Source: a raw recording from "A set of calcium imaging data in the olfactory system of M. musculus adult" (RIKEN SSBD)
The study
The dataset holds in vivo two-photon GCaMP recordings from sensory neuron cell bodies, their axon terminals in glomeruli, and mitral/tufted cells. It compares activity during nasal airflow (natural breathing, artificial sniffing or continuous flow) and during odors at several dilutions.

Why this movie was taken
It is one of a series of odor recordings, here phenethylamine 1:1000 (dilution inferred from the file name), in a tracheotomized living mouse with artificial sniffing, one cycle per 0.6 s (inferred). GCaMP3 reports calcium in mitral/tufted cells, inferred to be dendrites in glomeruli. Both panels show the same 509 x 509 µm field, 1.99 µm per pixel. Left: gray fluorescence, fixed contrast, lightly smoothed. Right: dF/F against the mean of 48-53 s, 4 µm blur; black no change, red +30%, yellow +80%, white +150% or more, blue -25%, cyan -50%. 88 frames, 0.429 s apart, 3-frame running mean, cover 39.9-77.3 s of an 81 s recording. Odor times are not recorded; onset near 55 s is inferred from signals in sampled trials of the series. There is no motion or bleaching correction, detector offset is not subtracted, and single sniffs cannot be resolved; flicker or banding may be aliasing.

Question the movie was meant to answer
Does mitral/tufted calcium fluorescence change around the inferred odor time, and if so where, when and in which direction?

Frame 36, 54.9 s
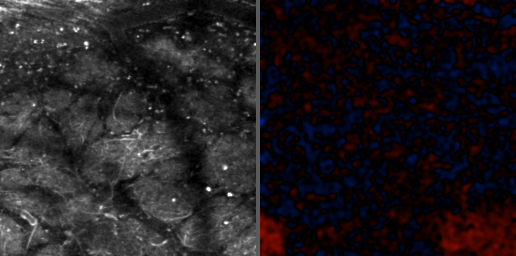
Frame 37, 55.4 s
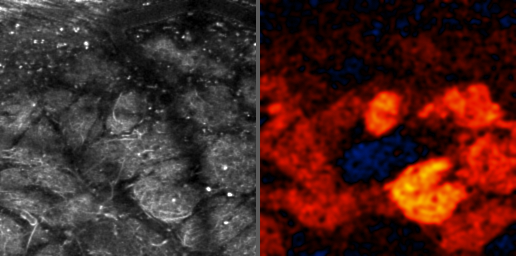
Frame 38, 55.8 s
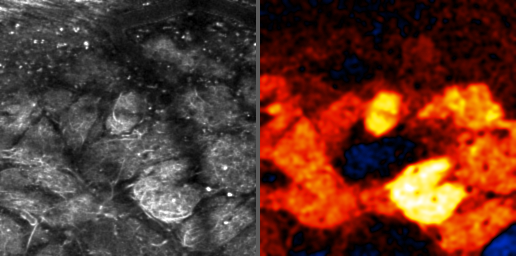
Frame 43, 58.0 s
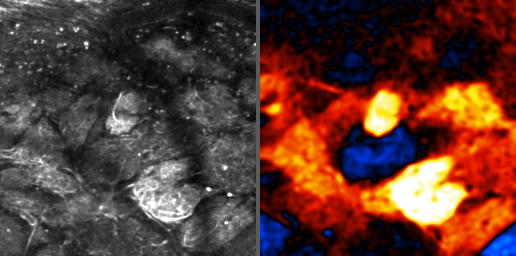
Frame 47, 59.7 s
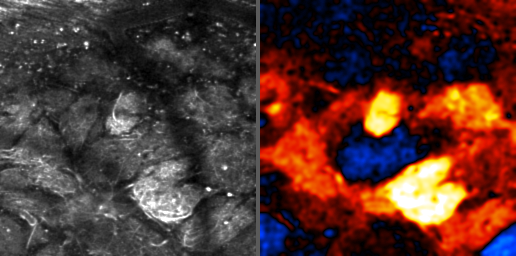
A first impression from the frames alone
One glomerulus shows brief excitation, long suppression, then a late overshoot. Seen: it is among the first to rise (about +15% at 54.9-55.8 s), reverses to about -15% by 58 s, stays there until about 70-71 s although the main excitation ends by 69 s, reaches baseline near 73.9 s and climbs to about +25-30% by 77.3 s. Inference: fast excitation meets a slower inhibition that outlasts odor, or sensory input is lost and then returns in excess. Recovery 5-6 s after offset is too slow for GCaMP3 kinetics alone. The notes report the same recovery order in two other trials.

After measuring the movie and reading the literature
Glomerulus flickers, falls silent, then rebounds late
In three of three repeats of one smell in what appears to be one mouse, a single odor-processing unit at the edge of the olfactory bulb went quiet during the odor, stayed quiet about three seconds after the others faded and then rose well above its starting level, after an opening flicker that was clear in only two of the three; its cause was not tested.

The cause is untested: no nerve-terminal, dilution, blank or blocker movie of this field was available, and the likely source paper could not be read. What follows concerns one glomerulus in three trials.

This glomerulus, cut by the bottom-left corner, was suppressed during phenethylamine, recovered late and overshot in 3 of 3 trials. dF/F was -15.7, -4.4 and -12.7% at 58-66 s and +26.8, +45.8 and +40.7% at 76-77.3 s (main, 4, 5). The largest excited glomerulus half-fell at 67.8 s each time; the corner left its floor 3.0-3.4 s later and was half-recovered after 3.4-4.7 s. The opening excitation is less secure: 14% and 9% in two trials but 3-4% in the third, against a pre-odor maximum of 2.4%. It is not early. Frame 36 has changed only in the rows scanned last, where a neighbor rises too.

The processing does not create the sequence. A step passed through the three-frame mean gives no early peak and no delay of seconds, and three baseline windows agree. Movement is at most 0.3 pixel and texture is preserved.

A 0.6 s sniff should alias to 0.286 cycles per frame. At that fixed frequency the corner is modulated before odor (0.065, 0.036, 0.084), drops to the background level of adjacent tissue during silence (0.009, 0.018, 0.013), and returns late at 0.086, 0.130 and 0.154, above every matched pre-odor window in 3 of 3, narrowly in the main movie. Rhythmic drive is thus lost and regained; whether in nose or bulb is unknown.

My inference is depolarization block of overloaded sensory neurons: a burst, silence while receptor current persists, then rebound. PMC11633753 shows this sequence in mitral/tufted cells, with the rapid adaptation also in nerve terminals. Phenylethylamine has very sensitive TAAR glomeruli, but this one is unidentified. Slow inhibition with rebound remains open, and off-responses after suppression are known. The bottom-right suppressed glomerulus is half-recovered by 68.3 s in 3 of 3 trials, so delay is not general.

Results against the reading: the weak opening in one trial; a late rise shared by the largest glomerulus (to 31-36%, r 0.99 between two ramps) and the oval (to 11-18%), which suggests a common post-odor influence; and a near-constant floor that holds here but not in the bottom-right glomerulus.

The event is real and repeatable, most likely a new case of a known kind. What remains new is the odor, the imposed sniffing, and the sniff signal that vanishes and returns larger.

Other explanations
Slow lateral or feedforward inhibition with rebound, 0.22. For: strong neighbors; known off-responses after suppression (PMC13066794). Against: it must last about 3 s beyond the fall of neighboring excitation, while the bottom-right suppressed glomerulus is half-recovered at 68.3 s in 3 of 3 trials. Untested: blockers.
Common slow post-odor change (odor clearance, air delivery, sniff drive, brain state), 0.18 as main cause of the late phase. For: shared rise in the largest glomerulus and the oval, 3 of 3. Against: left-middle, upper-right, right-edge and bottom-right glomeruli change by only a few points on average after 69-70.5 s, and it does not explain the silence. Untested: blank trial.
Odorant as antagonist or inverse agonist at the receptor, then release, 0.07. Against: opening excitation and large overshoot.
Motion, focus, bleaching, display or averaging artefact, 0.03. Against: shift at most 0.3 pixel, texture kept at 0.81-0.98, flat neighboring tissue, three-trial repeat, and a simulated step passed through the running mean gives no early peak and no delay of seconds.

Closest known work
Nearest: PMC11633753 (opened passages). Same: strong odor gives the most sensitive glomerulus a brief response, a drop below baseline and a delayed rebound in M/T cells; rapid adaptation also in nerve terminals under GABA-B/D2 block; modelled as depolarization block; the delay grows with stimulus strength. Differs: awake mice, ethyl tiglate and hexyl acetate, concentration series. Left as new here: phenethylamine, imposed sniffing, and loss then enlarged return of sniff-rate modulation in one glomerulus.
PMC13066794 (opened passages): M/T off-responses anticorrelated with on-responses, including rebound after suppression; population study.
PMC8059884 (opened passages): biphasic glutamate input in 3.5% of glomerulus-odor pairs; M/T suppression mostly mirrors input; no late overshoot in the passages read.
PMC3578271 (opened passages): odor-inhibited juxtaglomerular cells resume rapidly, 4 of 7 with rebound; another cell type.
PMC11908152 (opened passages): non-monotonic M/T glomeruli explained by inhibition.
PMC7198493 (opened passages): sensory neurons lacking OMP burst, then fall silent by depolarization.
PMC6056506 (opened passages): TAAR4 EC50 1.4e-11 M for phenylethylamine; no rebound in the passages read.

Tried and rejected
Early onset: rejected, raster order. Motion or focus: shift at most 0.3 pixel, texture 0.81-0.98. Baseline choice: 40-44, 44-48 and 48-53 s give the same gray-panel result, for example -18 to -19% then +36 to +38% in the main movie. Running mean: simulated step gives no early peak or multi-second delay; it blurs onset over three frames and cuts the sniff alias about fivefold. Ridge deconvolution rings near its null, so single-scan amplitudes are not used. First sniff estimate picked the best frequency and was biased; replaced by a fixed-frequency test with off-frequency and neighboring-tissue controls. Uniqueness of the late rise: rejected. Constant floor as a general rule: rejected by the bottom-right glomerulus. Gray-panel dF/F is 1.2-1.4 times the color values, probably a contrast offset; color values are quoted. Comparing gray levels across files assumes equal display contrast; the largest glomerulus agrees to about 1% before odor.

